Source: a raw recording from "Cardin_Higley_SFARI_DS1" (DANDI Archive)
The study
MeCP2 regulates gene expression; its loss causes Rett syndrome and its excess MECP2 duplication syndrome. The collection was made to compare large-scale neocortical activity in awake, head-fixed control, MeCP2 knock-down and MeCP2 overexpression mice.

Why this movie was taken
It is one recording of many, not chosen for its content, and may be uneventful. Female mouse "silver", CRISPR MeCP2 knock-down. Dorsal neocortex, both hemispheres from above. GCaMP brightens with pooled neural activity; the authors corrected for blood flow. Left: fluorescence, fixed contrast. Right: dF/F against each pixel's clip mean, -3.0% (black) to +3.4% (white). Clip 0 to 59.7 s, 200 frames about 0.3 s apart, each averaging 3 raw frames. No stimulus is listed. Wheel speed (2 s means): running about 0-20 s, slowing at 20-22 s, still about 22-34 s, running about 34-40 s, nearly still about 40-50 s, running again about 50-58 s, slow at the end. Face movement was also tracked. Limits: lines subsampled and interpolated, right panel smoothed, no motion or bleaching correction for this clip, scale unrecorded, view possibly rotated or mirrored. Midline and rear-vein changes are likely residual blood signal; mottling is noise.

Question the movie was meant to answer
How does cortical activity vary over time and across the two hemispheres, and does it relate to running or face movement?

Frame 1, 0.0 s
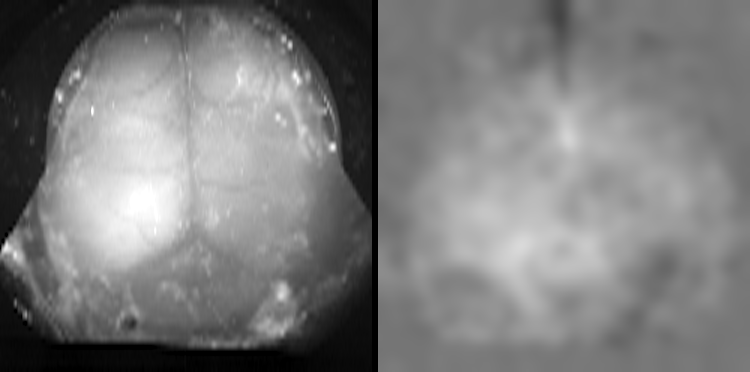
The two cortical hemispheres of an awake mouse lie side by side here, separated by the midline sinus and bounded behind by the large veins where the cortex ends. GCaMP in cortical neurons binds the calcium that enters during spiking, so each patch pools the activity of many cell bodies, dendrites and axons. In other mice, callosal fibres and shared thalamic input usually keep matching areas of the two sides in step, while running and facial movement, through arousal systems such as acetylcholine and noradrenaline, raise activity broadly. MeCP2 binds methylated DNA and tunes gene expression, so knocking it down could alter this coordination, though one animal cannot show that without controls.

The mouse is running, and both hemispheres sit modestly above their clip mean: central cortex by about 1% on both sides, posterior cortex by 1-1.7%, frontal cortex by only 0.2%. This broad, weak elevation fits an aroused, moving state. One hemisphere has much stronger resting fluorescence, especially posteromedially, probably from indicator expression or optical access. Central dF/F is equal on the two sides, but posterior dF/F is also higher in that hemisphere, so background light in the other may dilute its signal. The dark anterior midline and the bright spot behind it probably carry residual blood signal.

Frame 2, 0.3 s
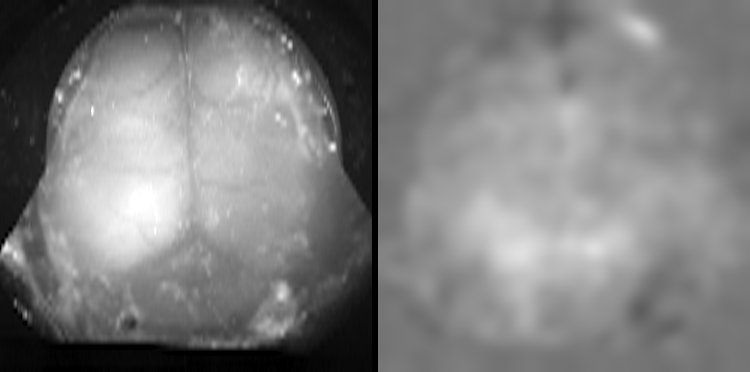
Posterior cortex barely changes in this first step while the mouse keeps running, so its activity is best read as holding its modest elevation. A patch near the posteromedial margin of each hemisphere stands out a little more clearly, reaching about 2% above its clip mean: the one in the more fluorescent hemisphere hardly rises, and its partner gains about 0.6%. Posterior cortex as a whole shifts by 0.2% or less, below its usual frame-to-frame flicker. Calcium entry with near-synchronous firing in visual or retrosplenial cortex could produce such patches, and their presence on both sides would suit shared thalamic, callosal or arousal drive. Both border the rear veins, however, where blood signal could contribute, and a single small step cannot establish neural recruitment.

The midline contrast partly fades in the same interval, by about half a percent, which changing blood content could explain. The sharp spot at the frontal rim sits at the window edge and is probably not neural.

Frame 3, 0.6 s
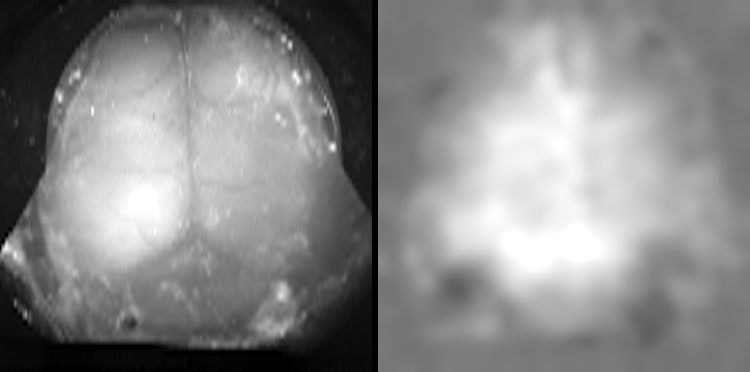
A large, nearly synchronous wave of activity now engages much of both hemispheres. Within about 0.3 s, medial and central cortex climbs from about 1% above its clip mean to 2-3%, and posteromedial cortex, probably retrosplenial and adjoining visual areas, reaches the top of the range. Frontal cortex rises less and far lateral cortex hardly at all, so this is not a uniform change in illumination, and bleaching could only lower the signal.

Both sides rise within one frame, which suits shared thalamic or neuromodulatory drive, with callosal axons helping to align them; the more fluorescent hemisphere rises somewhat more. The wheel average over these first two seconds is 9 cm/s, against about 20 cm/s just afterwards, so the mouse may be starting or speeding up its run now; a face movement or another fluctuation in arousal is also possible. The anterior midline's switch from dark to bright, and part of the peak by the rear veins, probably include blood signal, which could also brighten the cortex beside them.

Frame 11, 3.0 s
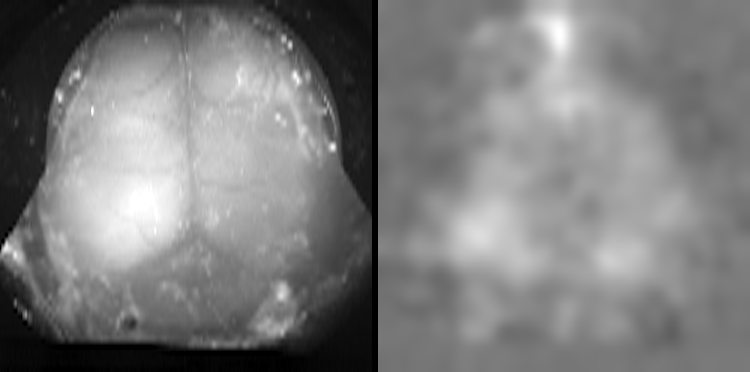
The cortex-wide wave peaks and then subsides while the mouse keeps running, so most of it is a transient rather than a steady correlate of running. Medial frontal, probably motor, cortex joins by 0.9 s, and central cortex peaks near 3% on both sides at 1.2 s. Since the wheel averages rise from 9 to 20 cm/s across this interval, the wave may accompany the speeding-up. Medial cortex falls back first. By 1.5 s the strongest activity is a posterolateral patch, probably visual cortex, in the more fluorescent hemisphere, which declines gradually to about 1.5% by 2.7 s. As firing drops, neurons clear calcium and GCaMP releases it over some hundreds of milliseconds; the patch's slower decline suggests that local firing lasted longer there.

By 3.0 s central cortex is still about 1% above its mean, and posterior patches stand out on both sides, at roughly 1.9% in the more fluorescent hemisphere and 1.2% in the other, the former rising again. A sharp V along the rear veins at 2.7 s, gone 0.3 s later, is probably vascular, as is the anterior midline signal.

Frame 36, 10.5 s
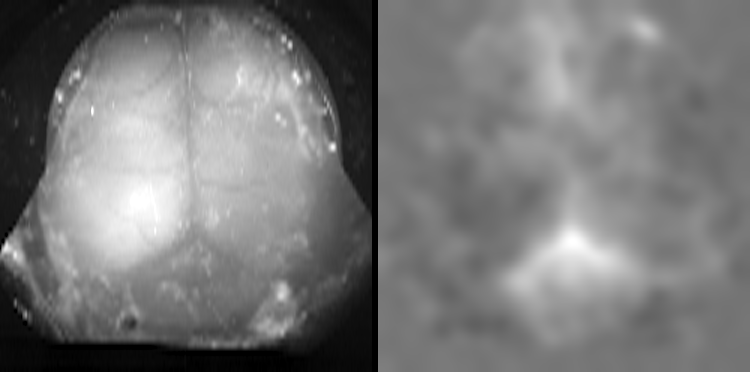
Cortical activity settles slowly while the mouse keeps running near 20 cm/s, but central cortex does not return to its mean. First, posterior cortex of the more fluorescent hemisphere, probably visual, flares again: it climbs to about 2.5% above its mean at 3.6 s while central cortex stays near 1%, and its partner opposite gains about half as much. That fades by 4.2 s. Central cortex holds at 1-1.5% to about 5.4 s, then drains, and from 6 to 10.5 s stays about 0.5-1% above its mean on both sides. Posterior cortex of the more fluorescent hemisphere falls furthest, reaching about 0.3% below its mean.

Running thus accompanies a small maintained elevation after a larger transient. In other mice, noradrenergic axons respond more transiently than cholinergic ones during long walking bouts (PMC10238096), so a similar change in arousal drive could shape this decay.

The strongest late signal is probably not neural. It follows the rear veins where they join the midline sinus, first along one branch, then from 7.2 s as a sharp, flickering inverted Y that is still present at 10.5 s. Changing blood volume or oxygenation, incompletely corrected, could produce this and may hide retrosplenial activity.

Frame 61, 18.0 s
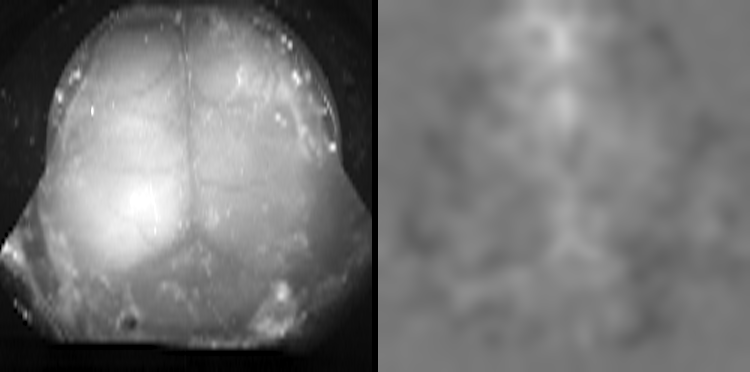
Central cortex on both sides, probably somatomotor, stays slightly active through another 7.5 s of running, about 0.3-1% above its mean, with no return of the early cortex-wide wave. A steady elevation this small, at a similar running speed, suggests that locomotion maintains modest drive while the large early wave needed something more, such as a change of state. The clearest regional change is posterior: cortex of the more fluorescent hemisphere sinks to about 0.7% below its mean by 15.3 s, with a weaker dip of about 0.4% opposite, then recovers by 18.0 s. Less synchronous firing in visual cortex could explain this, though the dip is weak.

A brief posterior rise on both sides at 10.8-11.1 s coincides with maximal signal at the rear veins and brightening of tissue behind the cortex, so blood probably contributes. The venous signal fades to near its mean by 14.7 s, flares to the top of the range at 16.8 s, and is mostly gone 1.2 s later. Because it repeatedly redraws the same junction while central cortex barely changes, and the tissue does not visibly shift, blood explains it better than firing.

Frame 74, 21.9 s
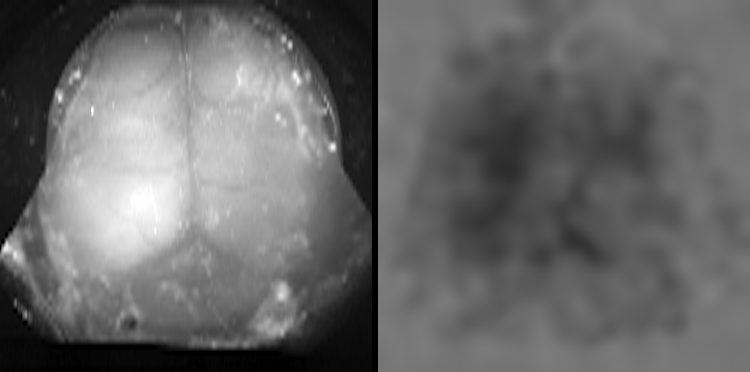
As the mouse slows from its run, central cortex on both sides loses activity together. Its small running-time elevation, about 0.5-0.8% and probably somatomotor, holds until 21.0 s, falls below its mean by 21.3 s, and by 21.9 s a broad central territory sits about 1.6% below its mean in the more fluorescent hemisphere and 1.2% below in the other. The deficit reaches further back in the former, where posterior cortex falls to -1.4%, while frontal and lateral margins fall less.

Reduced motor, sensory or arousal drive as running slows would let firing fall and neurons clear calcium, giving such a decline within about 0.9 s. Bleaching is too slow to explain it, but one slowing episode cannot establish the link. The rear veins and anterior midline fall at the same time, so blood signal may deepen the cortical loss.

Before the slowing, the rear venous junction dips deeply for a single frame at 19.8 s and rebounds by 20.1 s, taking posterior cortex on both sides down by roughly half a percent or more. A brief vascular change is the likeliest source, although posterior cortex could take part.

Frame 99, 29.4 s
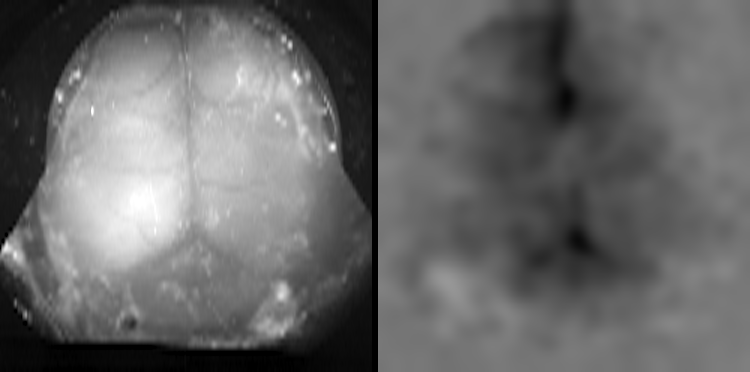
Central cortex on both sides goes through repeated, shared drops in activity while the mouse stands still. The slowing-related fall deepens to about 2% below the mean at 22.5 s, eases briefly at 23.1 s, and returns to the same depth at 24.3 s. Activity then jumps to within 0.5% of its mean in a single 0.3 s step at 24.6 s, sinks to about -1.8% at 25.8 s, rebounds to -0.5% by 26.4 s, stays near -2% from 27.0 to 28.5 s, and eases to about -1% by 29.4 s. Frontolateral cortex changes less.

Rebounds are abrupt and the falls slower, as if brief bursts of arousal interrupt a low resting state. In other stationary mice, whisker twitches and whisking activate cholinergic and noradrenergic axons across cortex (PMC10238096), so small face movements could time them; face movement here is lower than during running but not absent. The wheel records no movement, so locomotion is not the trigger.

The rear venous junction swings with these dips and jumps from dark to bright at 24.6 s, so residual blood signal probably contributes. It and the anterior midline stay darker than central cortex at 29.4 s, so the signals are partly separate.

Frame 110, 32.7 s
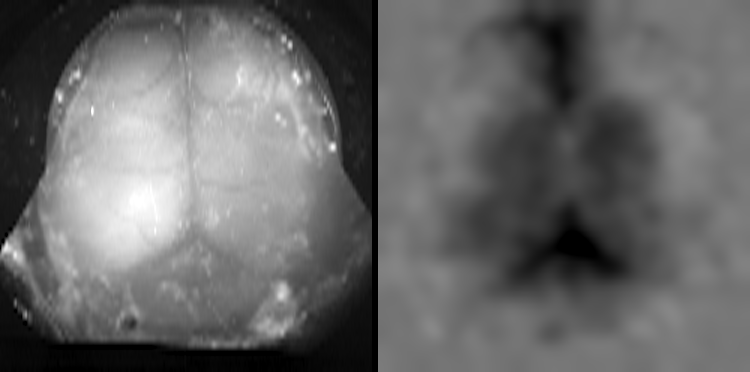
Central cortex on both sides, probably somatomotor, loses activity together again while the mouse stays still. Paired oval patches sit about 1% below their mean at 30.0 s, sink to roughly 1.7% below by 31.2 s, hold near 1.5% to 32.4 s, and begin to ease at 32.7 s. Posterolateral cortex of the more fluorescent hemisphere also dips to about -1.8%, with a smaller dip opposite, while far lateral cortex changes little. Such matched, regionally graded loss suits shared withdrawal of thalamic or arousal drive, with callosal axons helping alignment.

This is at least the fifth trough of the rest, and they come irregularly, about 1.5-3 s apart, with no wheel movement. This one lasts longest without an abrupt rebound, and face movement averages its lowest value so far between 30 and 32 s, which fits a deeper quiet state.

The rear venous junction sinks to the bottom of the range from 30.9 s and stays there. Because this lasts well over a second in a still mouse, blood volume or oxygenation is the likely cause. Its spread may mask retrosplenial activity, and residual blood signal could also deepen the central dips.

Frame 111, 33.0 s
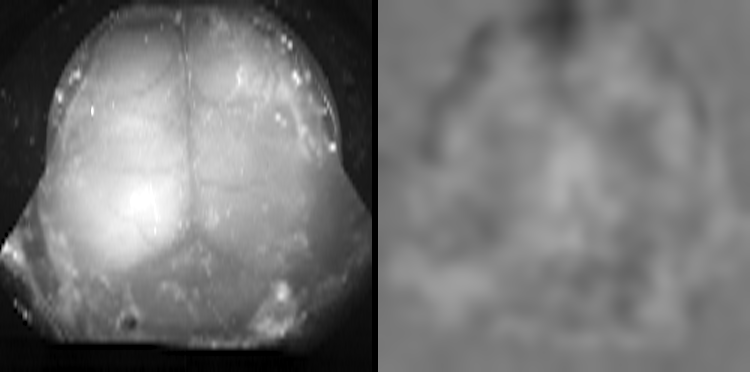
Central cortex on both sides abruptly comes out of its dip, before the wheel record shows running again. Within 0.3 s the paired territories, probably somatomotor, climb from about 1.3% below their mean to just above it, and posteromedial cortex reaches about 0.8% above. Face movement averages higher in this two-second window than in the one before, while the wheel still averages zero, so a renewed arousal or movement-preparation drive, reaching both hemispheres through thalamic and neuromodulatory inputs, could restart firing. In other mice whisker movement commonly begins before walking (PMC10238096). Weak deficits linger in posterolateral cortex of the more fluorescent hemisphere and in lateral central cortex of the other.

Some of the jump is probably not neural. The rear venous junction rebounds from the bottom of the range to above its mean in the same step, and since the tissue does not measurably shift sideways, a fast change in venous blood is the likelier cause. Dark arcs along both frontolateral window edges may reflect a minute displacement there, where the image contrast is steepest.

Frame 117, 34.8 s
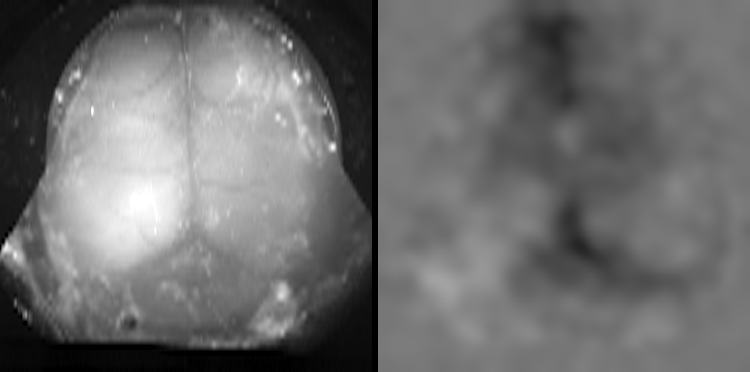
A brief activity wave crosses both hemispheres shortly before the new run, then gives way to a posterior response that is stronger on one side. At 33.3 s posteromedial cortex, probably retrosplenial, reaches 1.4-1.9% above its mean and central cortex about 1%, while frontal cortex stays near its mean; the central part is gone by 33.6 s. From 33.9 s posterior cortex, probably visual, rises in the more fluorescent hemisphere, peaks at about 1.5% at 34.2 s and mostly fades by 34.8 s. Its counterpart rises too, but only to about 0.6%.

This repeats the opening sequence in weaker form, suggesting a shared arousal or thalamic drive followed by longer local firing, although unequal indicator expression could exaggerate the asymmetry. By 34.8 s central cortex is again 0.7-0.9% below its mean. The wheel averages only 6 cm/s between 34 and 36 s and 24 cm/s afterwards, so the mouse may not yet have been running at that moment; the record is too coarse to say.

The rear venous junction darkens from 33.9 s, probably from blood signal.

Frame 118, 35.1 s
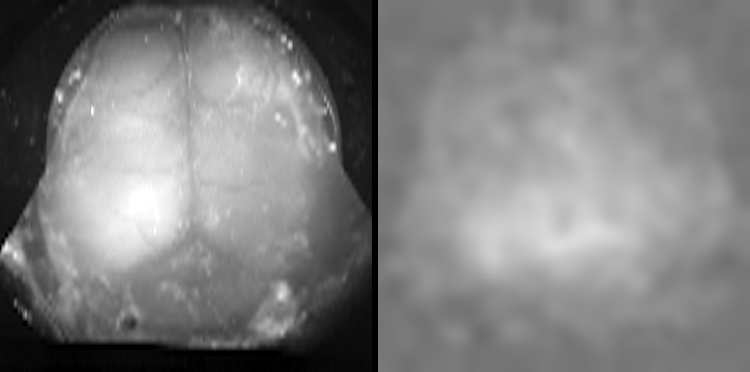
A second cortex-wide activation follows within about two seconds of the first, close to the start of the run. In 0.3 s central cortex on both sides, probably somatomotor, climbs from just under 1% below its mean to about 1% above it. Posterior cortex, probably visual and retrosplenial, reaches 1.5-2% above, while frontal and far lateral cortex rises to 0.6-0.9%. A renewed burst of shared arousal or thalamic drive could make neurons on both sides fire together this quickly, with callosal axons aiding alignment. Posterior activity is only slightly stronger in the more fluorescent hemisphere, so the other hemisphere takes part more fully than at 34.2 s. The low central level at 34.8 s was therefore a trough between activations. With speed averaging 6 cm/s now and 24 cm/s in the next two seconds, this activation may accompany running onset.

The rear venous junction and anterior midline flip from dark to bright in the same step. In other mice large draining veins quickly lose haemoglobin when locomotion starts (PMC11931294), which would absorb less light, so imperfectly corrected blood signal probably inflates the medial part of the rise; no sideways tissue shift is measurable.

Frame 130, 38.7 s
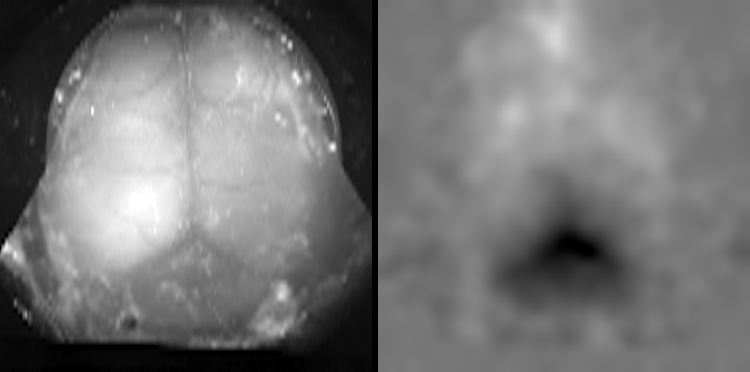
The second activation builds into a broad wave, then decays to a maintained central plateau while the mouse runs. At 35.7 s posteromedial cortex reaches about 2.5% above its mean on both sides and central cortex 2.2% in the more fluorescent hemisphere and 1.4% in the other; its spread into central cortex away from the veins makes a neural contribution likelier. The peak is over by 36.3 s, but central cortex stays roughly 0.5-1.4% above its mean through 38.7 s, well above its level at rest, so running does go with raised central activity, though not with a sustained wave. In other mice noradrenergic axons respond more transiently and cholinergic axons more steadily during long walking bouts (PMC10238096), which could give a peak followed by a plateau.

Posterior cortex of the more fluorescent hemisphere, probably visual, stays near 1.1-1.5% to 37.5 s and fades by 38.7 s, with only about 0.5% opposite. Its neighbouring central cortex is equally raised, so this tail is less focal than the earlier ones. By 38.7 s weak paired central patches, probably somatomotor, stand out at about 1% on both sides.

The rear venous junction darkens sharply by 36.3 s, then deepens and spreads as the anterior midline brightens. Residual blood signal probably explains both, and may hide retrosplenial activity.

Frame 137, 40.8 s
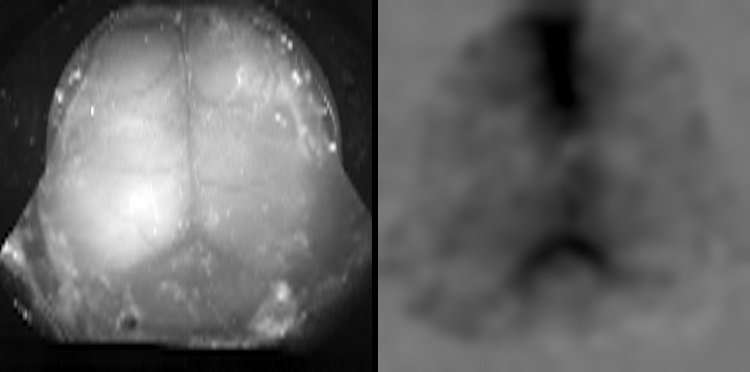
Cortical activity drains from both hemispheres as the mouse comes off its second run, much as it did at the first slowing. The weak paired central patches, probably somatomotor, flicker between about 0.2 and 0.7% above their mean until 39.9 s, and most central and posterior cortex is near its mean by 40.2 s. By 40.8 s a broad deficit of roughly 0.7-1% covers central and posterior cortex on both sides. Frontal cortex falls further, to 1.1-1.5% below, unlike at 21.9 s when central cortex led. Face movement averages as high as during the run, so slowing of the legs accompanies this fall better than a quiet face does. Falling motor or sensory drive could let neurons fire less and clear calcium, and this second episode modestly strengthens the link with slowing.

Part of the drop is probably not neural. The anterior midline darkens from 40.2 s, with fine side branches, and reaches the bottom of the range by 40.8 s, beside the frontal cortex that falls most. The rear venous junction clears by 39.9 s, then returns as a thin dark arch. Residual blood signal fits both, and could deepen the neighbouring cortical deficit.

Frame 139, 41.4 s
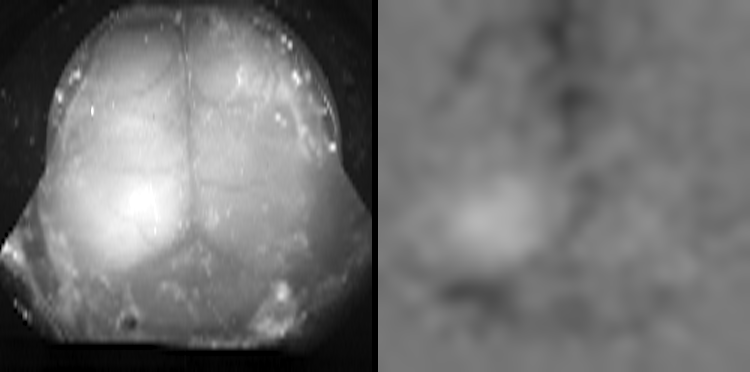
Posterior cortex of the more fluorescent hemisphere, probably visual, activates most strongly in a brief shared rebound as the mouse comes nearly to rest. At 41.1 s posterior cortex of that hemisphere edges just above its mean while the other side stays about 0.6% below. By 41.4 s the response has concentrated into a posterior patch about 1.3% above its mean. The matching area opposite reaches only 0.3%, but it too has climbed about 1.1% from the deficit at 40.8 s, half the climb of the patch, and central and frontal cortex recovers by a similar amount.

The patch therefore leads and exceeds a wider recovery, without a cortex-wide wave before it. Local recurrent firing or stronger one-sided thalamic input could produce this, though diluted signal opposite would make a shared response look unequal. Face movement averages as high as during the run although the wheel is almost still, so facial or other small movements could supply the drive.

The rear arch breaks up by 41.1 s, but the anterior midline stays dark until 41.4 s. Posterior cortex began recovering before that vascular signal cleared, which makes a shared artefact an unlikely cause of the patch.

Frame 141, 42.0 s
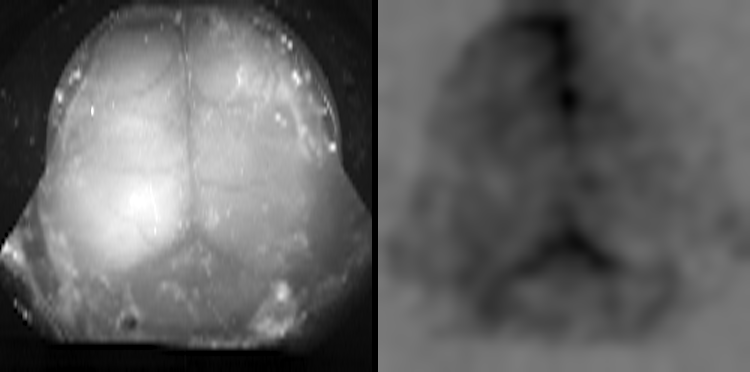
The posterior response in the more fluorescent hemisphere, probably visual cortex, ends quickly, and both hemispheres drop into another shared deficit while the mouse is nearly still. The patch falls from about 1.3% above its mean to its mean by 41.7 s, sooner than the earlier posterior tails faded, so local firing was probably brief. By 42.0 s most cortex is about 1-1.4% below its mean, somewhat deeper in the more fluorescent hemisphere and including frontal cortex. Withdrawal of shared arousal or thalamic drive could produce this, and face movement falls sharply in the next two seconds while the wheel stays still.

However, the midline sinus and rear veins darken together from 41.7 s and are about 2.5% below their mean by 42.0 s, and tissue behind the cortical border darkens by about 1%. Residual blood signal therefore probably contributes substantially, and may have hastened the patch's apparent decay. Because this resembles the 40.8 s drop, only 1.2 s later, slowing from the run now looks a less sufficient explanation for that earlier fall.

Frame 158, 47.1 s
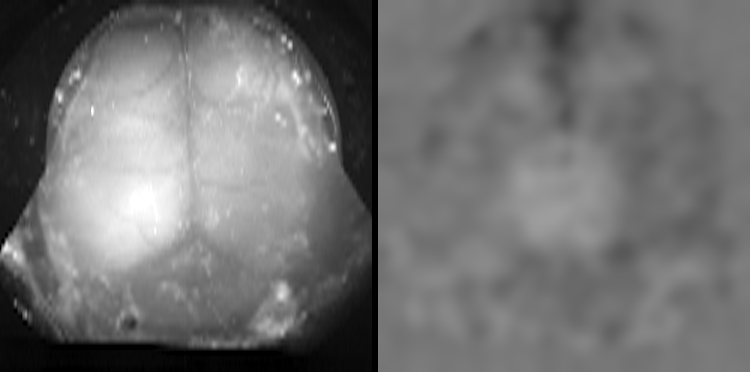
Both hemispheres sink into the deepest and longest loss of signal so far while the mouse is still, then recover within about a second. At 42.9 s paired central territories, probably somatomotor, and posterior cortex of the more fluorescent hemisphere are roughly 2% below their mean. From 43.8 to 46.2 s central cortex sits at about -2.5 to -2.8% on both sides and the midline is beyond the 3% display limit, while frontolateral cortex falls less. The drop at 42.0 s was therefore the start of a sustained deficit, not another brief dip.

Wheel speed is zero and face movement nearly as low as anywhere earlier, so withdrawal of arousal and thalamic drive in a quiet mouse could reduce firing on both sides. However, the midline and rear veins are darkest, and tissue behind the cortex falls by about 1.7%, so blood signal probably adds much of the depth.

By 47.1 s medial central-to-posterior cortex, possibly including retrosplenial areas, is about 0.5-0.8% above its mean on both sides, and central cortex is back near its mean. Face movement averages higher in this window while the wheel stays at zero, so renewed shared drive could explain the recovery without a run, although the veins' simultaneous rebound means part may be non-neural.

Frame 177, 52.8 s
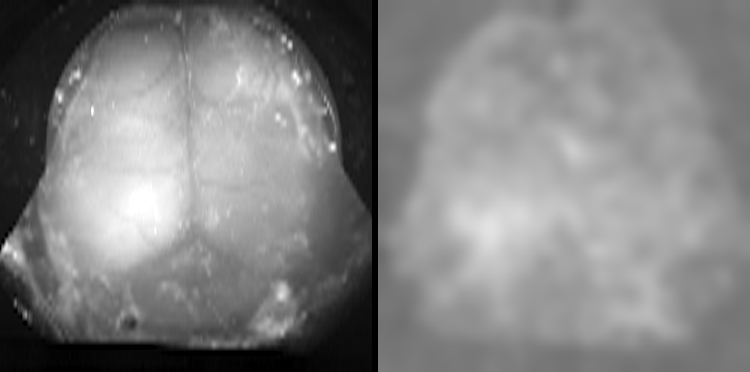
Both hemispheres switch from another low spell to a broad rise as the mouse begins its third run. The recovery at 47.1 s was only a brief interruption: by 48.3 s central cortex on both sides, probably somatomotor, is again about 1.7% below its mean, and it stays near -1 to -1.5% to 50.7 s. In two steps it then climbs above its mean by 51.3 s, with posteromedial cortex at about 1%, and by 51.9 s most cortex is roughly 1% above. The wheel averages only 2 cm/s between 50 and 52 s and 5 cm/s in the next two seconds, while face movement is already climbing, so renewed arousal and thalamic drive probably restarts firing as movement begins, before full running.

By 52.8 s posterior cortex, probably visual, has risen on both sides, to about 2.2% in the more fluorescent hemisphere and 1.4% in the other, ahead of central cortex at about 1%. The unequal size may partly reflect diluted signal on the dimmer side.

Tissue behind the cortical border stops being low from 48.9 s, while central cortex is still low, and is about 1% above its mean by 52.8 s. Residual blood signal therefore probably inflates the broad rise, though it explains the posterior lead less well.

